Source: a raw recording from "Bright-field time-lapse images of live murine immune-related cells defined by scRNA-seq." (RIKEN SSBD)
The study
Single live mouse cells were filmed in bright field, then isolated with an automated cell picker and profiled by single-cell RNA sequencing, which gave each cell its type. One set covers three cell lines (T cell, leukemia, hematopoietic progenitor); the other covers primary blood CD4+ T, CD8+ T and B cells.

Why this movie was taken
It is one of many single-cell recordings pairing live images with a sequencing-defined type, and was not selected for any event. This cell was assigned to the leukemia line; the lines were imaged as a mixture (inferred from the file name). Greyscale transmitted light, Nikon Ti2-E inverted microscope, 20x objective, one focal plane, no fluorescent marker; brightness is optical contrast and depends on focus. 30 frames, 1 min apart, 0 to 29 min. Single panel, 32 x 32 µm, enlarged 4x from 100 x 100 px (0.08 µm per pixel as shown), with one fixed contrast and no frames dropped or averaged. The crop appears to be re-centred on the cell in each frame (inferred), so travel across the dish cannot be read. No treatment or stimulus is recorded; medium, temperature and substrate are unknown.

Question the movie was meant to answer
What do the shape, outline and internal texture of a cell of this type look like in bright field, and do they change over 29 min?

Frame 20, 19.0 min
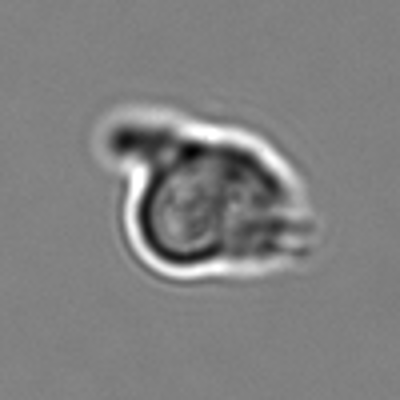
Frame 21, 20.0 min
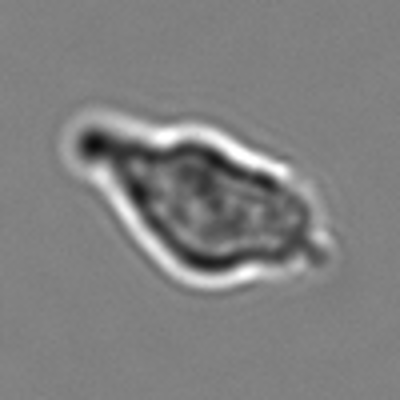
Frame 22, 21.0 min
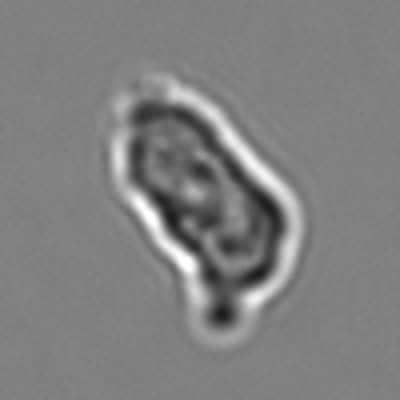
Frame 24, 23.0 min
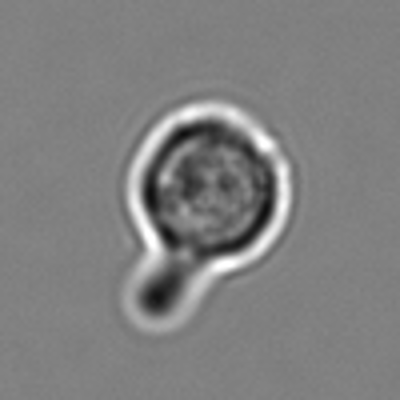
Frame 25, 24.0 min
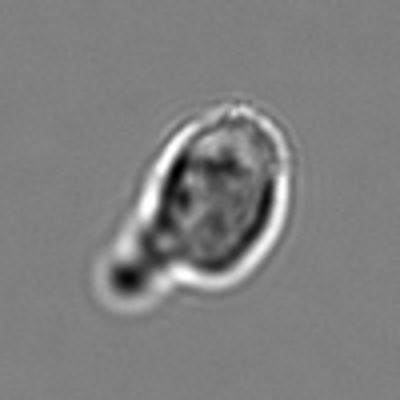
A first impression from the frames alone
Front and tail may swap identity while the cell keeps turning the same way. Seen: at 20 min the tail knob and the front spike lie at roughly opposite poles. By my eye estimate, the 21 min knob is about 55-60° clockwise (as displayed) of where the spike pointed. The opposite fringed pole has moved clockwise from the old tail bearing by about 40°, and at 22 min a small pale knob sits about 60° from that bearing. Inference: both poles turning the same way by similar amounts fits one modest continuing turn plus a swap of pole identity. The pivot reading needs a sudden turn of almost 130° against the prevailing direction. The 22 min pale knob would then be the old tail being dismantled, which the notes mention but do not test with pole geometry. If so, a tail-like pole could be reassigned within about a minute with no recorded stimulus. Weakness: with 1 min sampling and bulge asymmetry compatible with a pivot, neither reading is excluded.

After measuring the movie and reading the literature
Crawling leukemia cell may swap front and tail
In one of 27 one-minute steps, a crawling mouse leukemia cell's tail knob reappeared 17.5 µm away, near where its front had been; a rebuilt tail explains this with less movement than a whole-cell swing, but the film is too slow to exclude the swing.

The path of the tail within the decisive minute was not filmed. Faster imaging or a rear marker would be needed to tell a rebuilt tail from one swung round, so what follows is a preference, not proof.

This mouse leukemia cell crawls with a fringed front and a dark, raised knob behind, which looks like a uropod, the usual leukocyte tail. The first reader suspected that the poles exchanged roles at 20 to 21 min.

The geometry is real, in 1 of 27 one-minute steps. The knob bearing jumps by +125° and the front by +134°, far beyond every other step, while the body axis, ignoring which end is which, turns only 38° clockwise.

Re-centring can be undone. Faint background registers cleanly between crops, and a static cell gives 0-1 px shifts; two-step checks close within 1 px. This assumes the background pattern is fixed relative to the dish. Placed back, the cell's heading goes 343°, 26°, 98°: its travel turned counter-clockwise, contrary to 'keeps turning the same way'.

The tail had been almost fixed to one spot, then stretched to its longest distance from the body. In the next frame a knob sits 17.5 µm away, only 6.6 µm from the old front tip. Keeping their identities, the poles would have moved 17.5 and 21.1 µm while the cell moved 4.0 µm; exchanging, 6.6 and 11.2 µm. No other step in this movie favours exchange, and none of 29 in a tailed sibling. Ordinary motion sampled at 2 or 3 min gives no false exchange, and only a marginal one at 4 min.

The test has a limit: a true pivot this large would also score as an exchange. Evidence for a pivot includes the similar turn of both poles, the cell's own 15.4 µm knob step at 12 min, long steps in a faster sibling, and the published habit of polarised neutrophils to U-turn. Against it, the knob would have moved 16.3 µm relative to the body, twice its next largest.

Two details of the first reading weaken. The new front is 11.2 µm from the old tail, so the tail did not clearly become the front. The pale knob is 16.2 µm from the old tail, faint and at the advancing edge, probably a front bleb.

Reversal is known: stimulated HL60 cells in channels flip direction in 27 s. I found no spontaneous case in an untreated leukemia line, in a limited open-access search; the record does not mention it. Cause and mechanism are untested.

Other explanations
1. Fast pivot or U-turn with the same knob carried round, about 33%. For: polarised neutrophils often U-turn instead of repolarising (PMC8595366); both poles turned by similar amounts the same way, +125° and +134°, as a rigid pivot would give; 15.4 µm and +64° at 12-13 min show the knob can move fast; plate11_57 has a 16.7 µm knob step with a clear registration peak and others of 12-15 µm. Against: the knob would move 16.3 µm relative to the centroid, against at most 7.8 µm otherwise, toward 320° while travel turned to 98°.
2. Knob sliding round the edge or under the body, about 8%: neither excluded nor supported directly.
3. Re-centring, splice, missing interval or other cell, under 4%: registration is continuous and the centroid step of 4.0 µm ordinary. Enlargement and fixed contrast cannot move a knob by 17.5 µm. One-minute sampling is the real weakness, because it hides the path.
4. Pale knob as the old tail being dismantled, about 10% (a separate question): its distance from the old tail, weak contrast and place at the advancing edge favour a front bleb.
5. 'Keeps turning the same way': fits only the axis modulo 180°, or the poles if a swap is assumed. Travel heading turned about 115° counter-clockwise.

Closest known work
Nearest: PMC8595366 (opened). HL60 cells stimulated at the rear by optogenetics in straight channels reverse; direction flips 27 s after stimulation, more readily in weakly polarised, slow cells. Same: front-rear reversal within a minute. Differs: forced stimulus, 1D confinement, neutrophil-like cells. It also says polarised neutrophils often U-turn instead.
PMC10553818 (opened): back-stimulated HL-60 cells U-turn or depolarise, mostly turning continuously. This favours the pivot rival.
PMC2808253 (opened): nocodazole-treated T cells turn often, with uropod-like protrusions that form transiently and retract. Differs: drug-treated.
PMC9763939 (opened): confined B-leukemic lines with uropods; passages read report no spontaneous swap.
PMC7010256 (opened): polarised CLL cells filmed every 110 s; passages read report no swap.
PMC7153896 (abstract only): cells repolarise at the ends of microlanes. Differs: confined lanes.
Left as new: one candidate case without recorded stimulus in a freely crawling mouse leukemia cell.

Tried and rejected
Automatic darkest-blob knob detection often picked the body interior, so knobs were seeded by hand and refined in the main movie; in the siblings hand positions were used unrefined. Tail halo size does not separate old from new tails (2.0-2.4 µm). Knob step length alone is not decisive because a sibling has long steps. In plate13_42 two two-step registration checks failed by more than 2 px (starting at frames 15 and 17), and several plate11_57 steps have weak peaks, so its largest apparent steps (19-26 µm) are not relied on. The keep-or-swap test was checked for false positives by wider spacing and for jitter; its ability to tell a fast pivot from a swap could not be checked. The 14 min frame has no visible knob and was left out, so two one-minute steps are untested.

